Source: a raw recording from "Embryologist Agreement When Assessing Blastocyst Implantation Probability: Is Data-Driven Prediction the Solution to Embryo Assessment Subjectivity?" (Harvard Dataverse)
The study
143 time-lapse recordings, each of one human IVF embryo in a microwell. The deposit's spreadsheets show that embryologists and a model graded the videos for implantation probability, and that three embryologists gave Gardner scores. There are no treatment or control groups.

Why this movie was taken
It is one of the collection, made for assessing embryos from video; it was not chosen for any particular event and may be uneventful. Its grade and outcome are not given. One living embryo lies in a round culture microwell of a time-lapse incubator (EmbryoScope-type, inferred). Grey is label-free transmitted light at one focal plane, so there is no marker and out-of-plane parts blur; the large ring is the wall of the well. 465 frames, about 15.0 min apart (slightly uneven), from 1.1 h to 117.4 h on the instrument's clock; frame 100 = 25.9 h, 200 = 51.2 h, 300 = 76.1 h, 400 = 101.1 h. Clock zero is not stated (inferred: insemination). No stimulus or treatment is recorded; insemination method and culture conditions are unknown. Pixel size is not recorded. Made from compressed video, corner labels blanked, shrunk to 360 px, fixed contrast, no registration. Abrupt whole-field changes of position, focus or brightness are probably from the instrument or dish handling.

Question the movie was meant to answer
What does this embryo do over the recording, when does its appearance change, and how?

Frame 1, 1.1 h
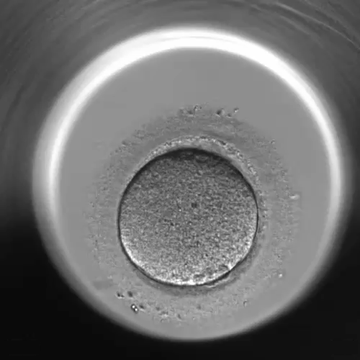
The subject is a single human egg, presumably just inseminated, at the very start of development. Its large cytoplasm holds the mitochondria, stored maternal RNA and proteins that will run the first cleavages until the embryonic genome takes over, in human embryos mainly around the four- to eight-cell stage. Around it lies the zona pellucida, a glycoprotein coat that keeps the blastomeres together. Normally sperm-triggered calcium oscillations release the egg from metaphase II, a second polar body is extruded, and two pronuclei form and later break down before the first mitosis. Cleavage, compaction and blastocyst formation follow over about five days. With no treatment applied, the recording asks how far and how regularly this embryo advances.

At present it is one undivided, round cell with evenly granular cytoplasm and no visible pronuclei, as expected if the clock starts at insemination. It nearly fills its coat; granular material lies in the narrow perivitelline space on one side, and a flattened sliver at the opposite margin may be a polar body, though one focal plane cannot settle this. The cumulus cells are gone, leaving only scattered remnants around the zona, which would fit ICSI. Fertilization itself is not yet demonstrated.

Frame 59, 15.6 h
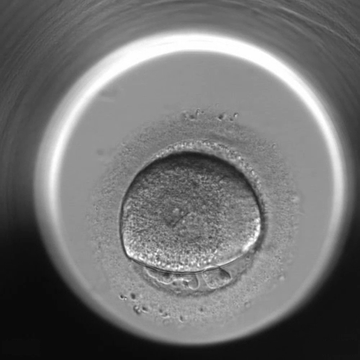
The egg has been activated and is now very probably a zygote, in the pronuclear stage. The sliver noted earlier persists and rounds up, which supports its being the first polar body; a second body appears apart from it between 3.6 and 5.9 h, fitting completion of meiosis II. From about 8 h the cell draws away from the zona on that side, flattening there and opening a wide perivitelline space where both bodies expand. Cortical actomyosin contraction and fluid loss probably contribute. By 15.6 h one body has become irregular, perhaps fragmenting.

Near the cell centre, a faint smooth-edged outline and a short oblique line emerge by 10.9 h and persist, most likely the boundary where two pronuclei meet, though one focal plane does not clearly resolve two complete circles. Granules meanwhile thin out beneath part of the cortex, clearest from 13.1 h. In other zygotes such a halo reflects mitochondria and other organelles gathering inward along sperm-aster microtubules. No cleavage has begun.

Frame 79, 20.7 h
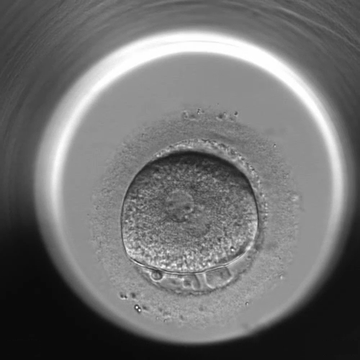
The zygote now shows two pronuclei, making normal two-pronuclear fertilization likely and strengthening the earlier reading of the central line as their shared boundary. That line is sharp at 16.4 h, then gives way to small spots as the pronuclei's rounded outlines emerge. By 18.9 h both are discernible, abutting near the cell centre. The spots, probably nucleolar precursor bodies, lie mainly toward the contact side of the clearer pronucleus. In other zygotes these bodies and chromatin gather there, near the centrosomes, which helps bring the two parental genomes together on the first spindle. DNA replication is probably under way or finished, but is invisible here.

At 20.7 h one pronucleus remains distinct; the other is faint, more likely from focus than breakdown. Granules have meanwhile refilled much of the cleared cortex, suggesting that organelles are redistributing before mitosis. In the perivitelline space, a small round vesicle becomes distinct from about 19.9 h, consistent with continued polar-body fragmentation. No cleavage has started.

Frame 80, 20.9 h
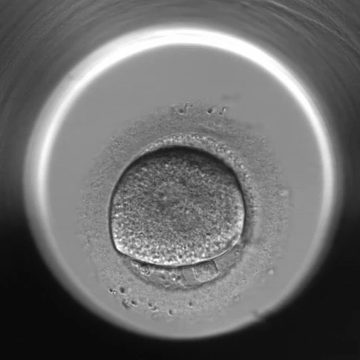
The zygote remains a single cell, and nothing in this 15-minute step demonstrates a new stage. The pronucleus that was distinct at 20.7 h has lost its clear outline; only a faint, slightly smoother patch with a few indistinct spots remains in about the same part of the cytoplasm. Pronuclear envelope breakdown could do this, since mitotic kinases such as CDK1 dismantle the lamina and pores within minutes and let granular cytoplasm flood the nuclear space. However, the whole well shifted at this step and the focal plane changed too: the round perivitelline vesicle and the debris on the zona blur or change appearance together, so a pronucleus left out of focus is the simpler explanation.

The flattened cortex, the wide perivitelline space and the polar-body fragments are otherwise retained, with no furrow or elongation. If the pronuclei reappear, breakdown is ruled out; if they stay absent and cleavage follows within a few hours, it becomes likely.

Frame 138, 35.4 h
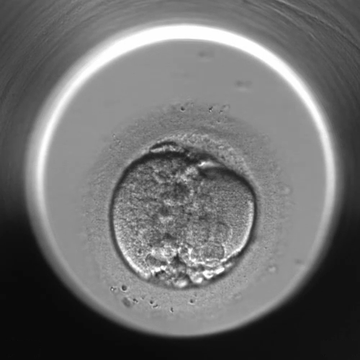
The zygote has gone through its first mitosis and divided, though messily: the embryo is probably at a two-cell stage with substantial fragmentation. Both pronuclei are faintly visible again at 21.2–21.7 h, so their envelopes were still intact at 20.9 h. They fade by 22.2 h and are absent from 22.4 h, just as the cell rounds, fills much of the perivitelline gap and becomes evenly granular. Envelope breakdown therefore falls at about 22 h; rounding fits stiffening of the mitotic cortex.

The surface stays smooth until 24.9 h, ruffles all round at 25.2 h, and is crossed by ragged creases at 25.7 h. By 25.9 h two cells face each other across a cleft lined with round blebs, about 3.5 h after breakdown. From 26.4 h fragments and one cell overlap the other, which looks like a smaller, notched lobe, so a third blastomere cannot be excluded. Fragments also crowd the opposite margin, mixed with polar-body remnants. Unstable actomyosin around the furrow probably pinched them off; an abnormal spindle could contribute.

From 30.7 h the notch becomes shallower and the cells press together, as in interphase. Smooth round outlines, clear in the smaller lobe from about 33 h, could be several nuclei, common at this stage (25 of 31 zygotes in one study of discarded embryos, PMC11199590), or overlying fragments. No second cleavage is evident.

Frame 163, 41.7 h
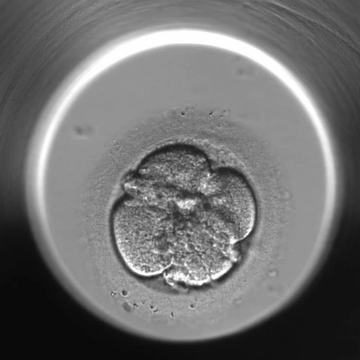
The embryo has completed its second round of cleavage, and both blastomeres divided, giving four main cells. At 36.4 and 37.4 h a sharper cleft separates just two cells, making the third blastomere I left open unlikely. One cell elongates at 37.7 h and has divided by 37.9 h; the other, which carried the round outlines, divides between 38.2 and 38.4 h. The two divisions thus fall within about half an hour, roughly 12 h after the first cleavage, a usual cell-cycle length for human embryos.

The smooth round outlines weaken between 37.2 and 37.4 h, leave traces at 37.7 h and are gone by 37.9 h, just before that cell divides. This fits nuclear envelope breakdown and keeps multinucleation plausible. Debris on the zona stays equally sharp, so a focus change explains the loss less well, but fragments moving off the cell remain possible.

One daughter of this cell is smooth at 38.7 h and creased and cobbled by 38.9 h. So abrupt a change, minutes after cytokinesis, suggests an unsettled, blebbing cortex, though fragments sliding over the cell would look similar.

From 39.7 h the four cells flatten against one another, probably as mitotic cortical tension relaxes and they re-enter interphase; this is too early to call compaction. Fragments remain in the clefts.

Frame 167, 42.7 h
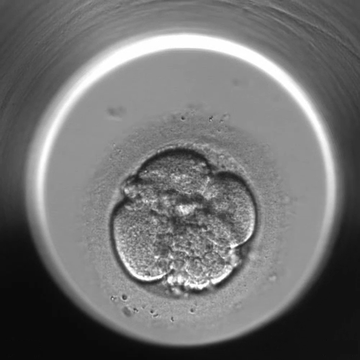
The embryo stays at four main cells, settled in interphase about four hours after the second cleavage. None of the four rounds up or forms a furrow, and their contacts hold their shape, so the cortex is probably relaxed while DNA replication goes on unseen.

The only activity is in the cobbled blastomere and the clefts beside it. Its long crease at 41.7 h becomes less distinct, and small round outlines show up near its outer margin from 42.0 h, with several clear by 42.7 h, including some in the neighbouring cleft. Their number, their varied size and their extension into the cleft favour fragments or blebs lying over the cell, rather than several nuclei within it. Fragments in the opposite cleft also look rounder, as membrane-bound pieces would under surface tension, although slight focus differences could contribute. Whether this blastomere is still shedding cytoplasm or its existing fragments are only rearranging cannot be told; the other three keep smooth outer margins.

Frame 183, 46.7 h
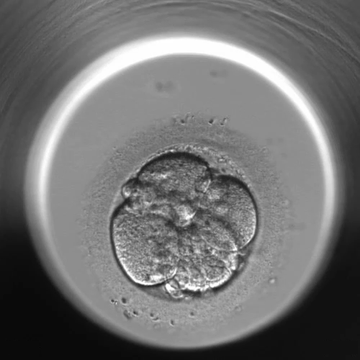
The embryo holds at four main cells about eight hours after its second cleavage, still apparently in interphase: no cell rounds up or furrows, and no nucleus is clearly resolved.

The cobbled blastomere remains the restless one. Small round outlines spread over much of it between 43.5 and 45.5 h, their arrangement shifting from frame to frame. By 46.0–46.7 h they are less distinct, giving way to finer creases. Such turnover fits blebs that swell and retract as actomyosin and membrane attachment change, or mobile fragments lying over the cell; fixed internal vacuoles fit less well. Fragment resorption is possible but cannot be shown in one focal plane.

This cell's curved borders with its neighbours become clearer, supporting the reading that it is still a coherent cell rather than a heap of fragments. In two outer clefts, debris resolves into fewer, smoother rounded bodies, probably by surface-tension rounding or regrouping, perhaps with fusion.

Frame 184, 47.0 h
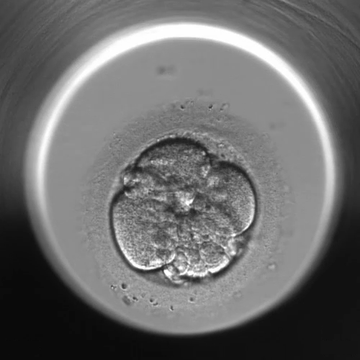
The embryo remains at four main cells, apparently in interphase, and this 15-minute step shows no new developmental stage. The three smoother blastomeres keep their outlines and contacts, with no rounding or furrow, so a third cleavage has not begun about eight hours after the second.

The cobbled blastomere again shows several round outlines near its outer margin, where finer creases dominated at 46.7 h. Its curved border with one neighbour is fainter, and bodies in the adjoining clefts look different too. Their return makes lasting resorption of those structures less likely and would fit continued blebbing or shifting fragments. However, the whole well moved at this step, and the distinct round body in a cleft on the embryo's far side also lost definition, so a slightly different focal plane or tilt could account for much of this. The faded border therefore does not show that the cells have fused or begun compacting.

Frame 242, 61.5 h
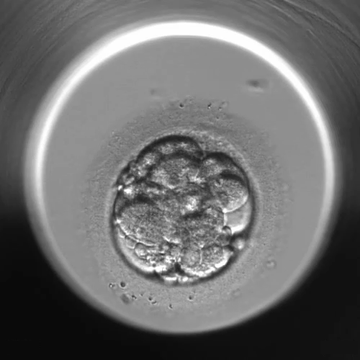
The embryo has left the long four-cell interphase and entered its third round of cleavage, which is uneven and sheds more fragments. The four cells are still distinct at 51.7 h, and a sharp border has reappeared beside the cobbled blastomere, confirming that the border faded at 47.0 h was not fusion. From 52.7 h one cell rounds up and internal borders reorganize. At 55.0 h the cobbled blastomere contracts and throws out large clear blebs that shrink by 56.8 h, and by then smaller granular profiles replace some of the large cells. One smooth cell stays whole until 56.8 h and divides between 57.1 and 57.5 h. This onset, about 14–15 h after the second cleavage, fits a normal cycle length, with asynchronous divisions.

Pale, nearly granule-free compartments open beside the granular cells while retaining much of the old outer contour. The first appears at 55.2–56.0 h. The second bulges out at 57.1–57.5 h exactly as the smooth cell divides; a granular daughter then occupies much of it, leaving a clear crescent. That timing favours organelle-poor cytoplasm segregated during cytokinesis over a fluid space or an out-of-focus cell. Small vesicles crowd the first, suggesting further fragmentation. Overlap prevents a reliable cell count, and the scalloped outline argues against compaction.

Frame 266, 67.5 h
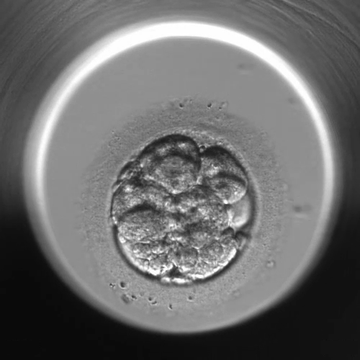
The embryo appears to be in a mainly interphase period after its third cleavage, with no clear new division wave. The main granular profiles persist, but overlap still prevents a firm count. The cell at one pole develops a smoother, more complete border from 65.5 h, with a deep cleft toward its neighbour. Such separate curved margins argue against compaction, which in other embryos requires E-cadherin adhesion and actomyosin tension to flatten contacts. Faint oval or dark-centred areas in this cell and a smaller neighbour at 66.5–67.5 h could be nuclei, but are not resolved.

The fragments are more active. Vesicles in the first pale compartment become a denser cobbled mass that occupies more of its clear space, and a broader granular profile replaces the bright debris along one flank by 66.5 h. Rearrangement is likely; a late division or overlap could contribute. The second pale compartment stays granule-free but narrows, making an ordinary out-of-focus cell less likely and favouring an organelle-poor fragment or fluid space.

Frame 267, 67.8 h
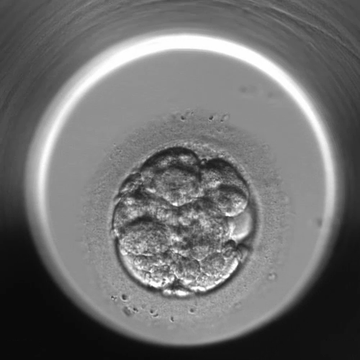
The embryo holds its post-cleavage arrangement, and this 15-minute step shows no new division, compaction or cell loss. The whole well shifted, carrying the embryo with it. The main granular profiles keep their relative positions, and the cell at the pole and its smaller neighbour retain their curved borders. Contacts are therefore not yet flattening, and the cells are probably still in interphase.

The dark-centred area in the smaller neighbour persists, so it is not a one-frame flicker. A nucleus remains possible, but no clear envelope is visible and overlying material could look the same.

The cobbled fragment mass and the granule-free compartment also persist. Small bodies beside that compartment look rounder and more separate, and some borders within the cobbled mass are crisper. A slight focus change accompanying the shift could explain both, so neither demonstrates fresh fragmentation or the narrowing compartment reopening.

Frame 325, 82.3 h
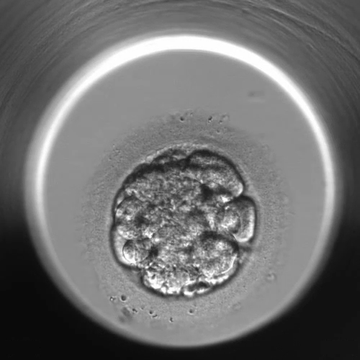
The embryo has probably gone through a fourth round of cleavage and is now starting to compact, though only partially. The cells hold their arrangement through 72.5 h, so the long interphase continued. Between 75.0 and 77.5 h several large profiles reorganize and new curved borders appear, including a rounded cell beside the pole; more cells round up or split between 78.1 and 79.3 h. Asynchronous division fits best, starting about 22 h after the third round began, but overlap still prevents a count.

From 79.8 h borders in the central mass fade, and by 82.3 h much of it reads as one granular sheet. In other human embryos, E-cadherin contacts and cortical actomyosin tension flatten blastomeres together in this way around day four. Focus or overlap could add to the blurring.

Several lobes remain outside, separated by deep clefts, and the cobbled fragment mass persists at one margin. A rounded granular body comes to lie inside the granule-free compartment between 78.6 and 80.1 h, and the whole becomes a bulging, sharply bounded lobe. A membrane-bound structure therefore fits better than a fluid space: a cell with an organelle-poor rim, or an excluded fragment. A similar lobe, also with a round inclusion, forms on the opposite side.

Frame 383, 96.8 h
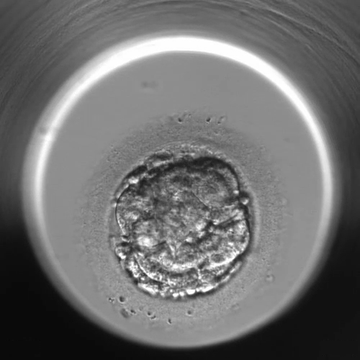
The embryo completes most of its compaction, forming a morula that leaves fragments outside, and then begins reorganizing internally. From 84.8 to 89.6 h the remaining lobes flatten into the central mass and their clefts shallow. By 92.1 h it has a nearly smooth outline and few internal borders, consistent with E-cadherin contacts spreading while cortical actomyosin pulls the outer surface taut. Small fragments collect around its rim, probably because they cannot sustain adhesion and contractility.

Both lobes with round inclusions join the mass. One keeps a thinning clear rim until about 89 h; the other becomes evenly granular and continuous with its neighbours by 88 h, while vesicles crowd just outside it. They were therefore probably living cells with organelle-poor margins rather than excluded fragments.

From about 93 h thin borders reappear and by 94.3 h converge near the centre. A smooth gap opens between cells beneath one flank at 95.3–95.8 h and closes by 96.1 h; by 96.8 h curved seams and a cleft from one margin divide the mass. Fluid pumped between cells at the start of cavitation could open these spaces and briefly escape, but partial decompaction or division would look similar. No distinct blastocoel or expansion is visible.

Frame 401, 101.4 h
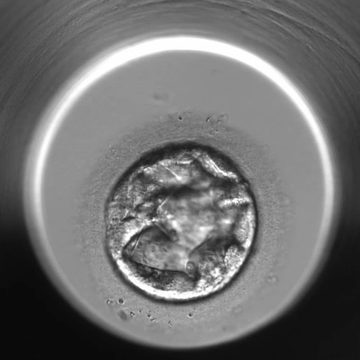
The embryo is cavitating and becoming a blastocyst, which makes fluid the better explanation for the seams at 96.8 h than decompaction or division alone. Clefts widen among the cells at 97.6–98.4 h, a clear space opens along one flank by 99.1 h, and a second, sharply bordered one lies beside it by 99.9 h. Both enlarge by 101.4 h, with thin strands and partitions still dividing them, probably stretched cells or contacts not yet parted.

In other mammalian embryos, outer cells pump sodium inward with Na⁺/K⁺-ATPase, water follows, and tight junctions hold it in; small lumens then merge into one blastocoel. Such pressure would explain why the notched outline becomes smooth and round and the embryo modestly wider, pressing outward against the zona. The rim fragments lose distinctness, probably flattened there or hidden.

Granular cells line one side, but a compact inner cell mass is not yet identifiable.

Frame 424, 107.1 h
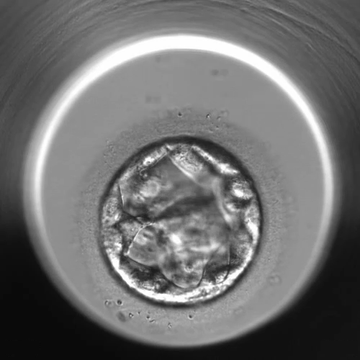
The blastocyst partly collapses, refills, and then expands past its earlier size, so fluid accumulation is winning over leakage. The collapse is abrupt: between 101.9 and 102.2 h the embryo narrows by about 4%, rounded cells bulge where the clear spaces were and the outline roughens. It is narrowest, about 5% down, at 102.9–103.1 h and still contracted at 103.4 h. In other blastocysts, such collapses follow brief failure of tight junctions, often when trophectoderm cells divide, or actomyosin contraction. Either is possible here, as no mitosis is resolved.

By 104.4 h a large clear space opens on the opposite side from the earlier cavities, and the embryo regains its width. After a pause of about an hour it widens further, to about 6% beyond its 101.4 h width by 107.1 h. Fast recovery implies that the epithelium resealed and ion-driven water entry continued. Peripheral cells are drawn into angular, thin-edged profiles, as expected of trophectoderm stretched by pressure.

A granular mass crossing the lumen could be inner cell mass, or out-of-focus wall cells; it is not compact enough to decide.

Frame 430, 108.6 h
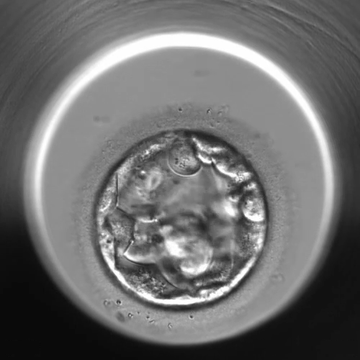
The blastocyst keeps expanding, widening by about another 5%, so ion-driven water entry still exceeds leakage, and the earlier collapse was only a temporary setback. The dark band across the lumen breaks up by 108.4 h, and the taut border of the angular cell on one flank becomes shorter and blunter. Internal contacts are probably being stretched and released as the cavity opens, although focus could alter the band.

Some wall cells round up instead of thinning. One is a flat wedge at 107.1 h, bulges inward from 107.9 h and is nearly spherical by 108.6 h, with dark specks clustered inside; its neighbours form scallops, and another round profile appears on a nearby flank by 108.4 h. Mitotic rounding of trophectoderm is plausible, since continued expansion implies that the epithelium stays sealed, but no division is seen. A dying or extruding cell is the alternative.

The granular mass deeper in the lumen looks rounder, making it a better inner cell mass candidate, but it remains out of focus.

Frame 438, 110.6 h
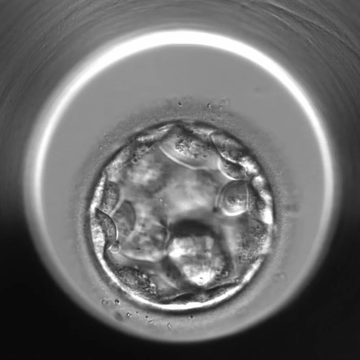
The blastocyst keeps inflating, about 7% wider in two hours, and its zona thins as fluid pressure pushes the wall outward. The speckled round wall cell spreads back out from 108.9 h and is a broad, shallow lens by 109.4 h, its specks still inside. This argues against death or extrusion. Mitotic rounding followed by respreading remains possible, but no cleavage plane or clear daughter pair is seen, so stretching of the sealed epithelium would also explain it.

Other cells still bulge inward: smooth domes replace the angular cell on one flank by 110.4 h, and a nearly spherical cell with a curved internal contour becomes clear on the opposite flank, where only a blurred bright patch lay before. Focus may contribute there.

The deeper granular mass gains a steep, defined edge from 109.4 h and stays compact against one wall, making it the probable inner cell mass. Greater cohesion is likely, though a focus change could sharpen it too.

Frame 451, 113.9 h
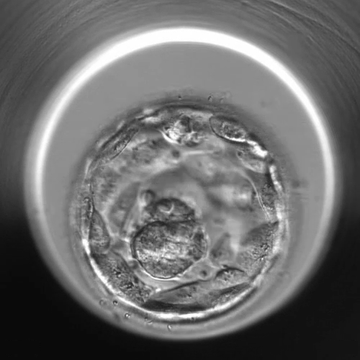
The blastocyst expands faster than it leaks, widening by roughly 10% in just over three hours and pressing the zona into a thinner shell. The wall follows: the domed cell on one flank flattens, and the nearly spherical cell opposite gives way to a long, thin curved border from 112.4 h. These cells are probably spreading as trophectoderm under fluid pressure. Near the speckled cell, a rounded profile at 113.4 h becomes an irregular cluster by 113.9 h; division, blebbing or cell death could explain it.

The deeper mass resolves by 112.4 h into a densely granular, cohesive cluster with a sharp border, strongly supporting its identity as the inner cell mass. Expansion probably shifted it into the focal plane, so its sudden clarity and larger profile need not mean growth. Its margin turns lobed, and by 113.9 h a crease separates a small cap from the main body, through rearrangement or a changed optical section. Small round bodies beside it could be fragments or excluded cells.

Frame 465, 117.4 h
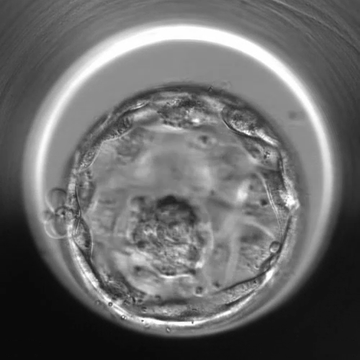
The blastocyst widens by roughly another 11% and probably begins to hatch. At 115.9 h a clear, thin-walled vesicle protrudes outside the zona on one flank. It swells and is joined by others from 116.4 h, and by 117.4 h several cluster beside a pinched wall cell. They are probably trophectoderm blebs or processes squeezed through a narrow breach by cavity pressure and actomyosin contraction. The ICSI puncture, if there was one, or local zona thinning could provide the opening. Extruded fragments are an alternative, since no whole cell is seen to exit. On the opposite flank the wall draws out into a small pointed bulge that persists in the same place from about 116 h to the end and brightens. The zona is probably yielding locally there, perhaps toward a second breach, but nothing is yet seen outside it.

Continued inflation implies that the epithelium stays sealed. The irregular cluster beside the speckled cell spreads into a flatter granular profile, favouring stretched living cells over death.

The inner cell mass remains cohesive but becomes coarsely cobbled from 115.1 h, losing its crease and sharp border. Rearrangement or a changed focal section could explain this. The recording ends with an expanded blastocyst still mostly within its zona.

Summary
A fertilized human egg divides on maternal stores, then its cells adhere, seal into an epithelium and pump fluid to form a blastocyst. Here a second polar body probably appeared by about 4.4 h and two pronuclei were discernible by 18.9 h. They faded at about 22 h as the cell rounded for mitosis. First cleavage, at 25.2–25.9 h, shed many fragments. Both blastomeres divided at 37.7–38.4 h, giving four cells. A third, uneven round ran from about 52.7 to 57.5 h, with clear, granule-poor compartments appearing as cells divided, and a probable fourth ran from about 75 to 79 h. Compaction started near 80 h and gave a nearly smooth morula by 92.1 h, with small fragments left at its rim. Seams appeared by 96.8 h and fluid spaces by 99.1 h. The blastocyst partly collapsed at 102.2 h and had refilled by 104.4 h. It then became about one and a half times as wide between 101.4 and 117.4 h, thinning the zona and stretching the trophectoderm. A probable inner cell mass resolved by 112.4 h, and vesicles protruded outside the zona from 115.9 h.

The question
The embryo advances from one cell to an expanded blastocyst that is probably starting to hatch, despite fragmented early cleavage. The movie answers this clearly for overall progress: compare the single cell at 1.1 h, four cells at 41.7 h, the fragmented multicellular embryo at 67.5 h, the cavitating embryo at 101.4 h and the expanded blastocyst at 117.4 h. Its appearance changes most during the cleavages, at compaction (79.8–92.1 h) and during cavitation and expansion (99.1–117.4 h); long interphases separate the cleavages. It answers only partly at finer scale. Overlap prevents cell counts after four cells, nuclear events after the pronuclear stage are inferred, and hatching is incomplete. Implantation potential cannot be judged from it.

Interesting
1. Fragmented first cleavage did not prevent blastocyst formation. Compaction may have excluded small fragments while retaining viable cells; two lobes with round inclusions had joined the mass by 89.6 h. Exclusion of fragments is fairly likely, but their fate is uncertain. Multi-plane imaging with membrane and DNA labels in donated research embryos, plus sequencing of fragments, could test it.

2. Smooth round outlines in one two-cell blastomere weakened from 37.2 h and were gone by 37.9 h, shortly before it divided. This could be multinucleation followed by nuclear envelope breakdown. Confidence is low to moderate, because fragments could mimic it. In labelled human embryos many multinucleated blastomeres give mononucleated daughters after the second mitosis (PMC11199590). Live chromatin imaging and later single-cell karyotyping would show whether the nuclei rejoined one spindle here or produced mosaicism.

3. Vesicles emerged beside a pinched wall cell while the cavity stayed inflated, and the wall bulged on the opposite flank. Trophectoderm may bleb through a narrow zona breach without losing its seal. Confidence is moderate; extruded fragments remain possible. Insemination records, longer imaging, membrane labelling and comparing ICSI with conventional IVF embryos could test this.

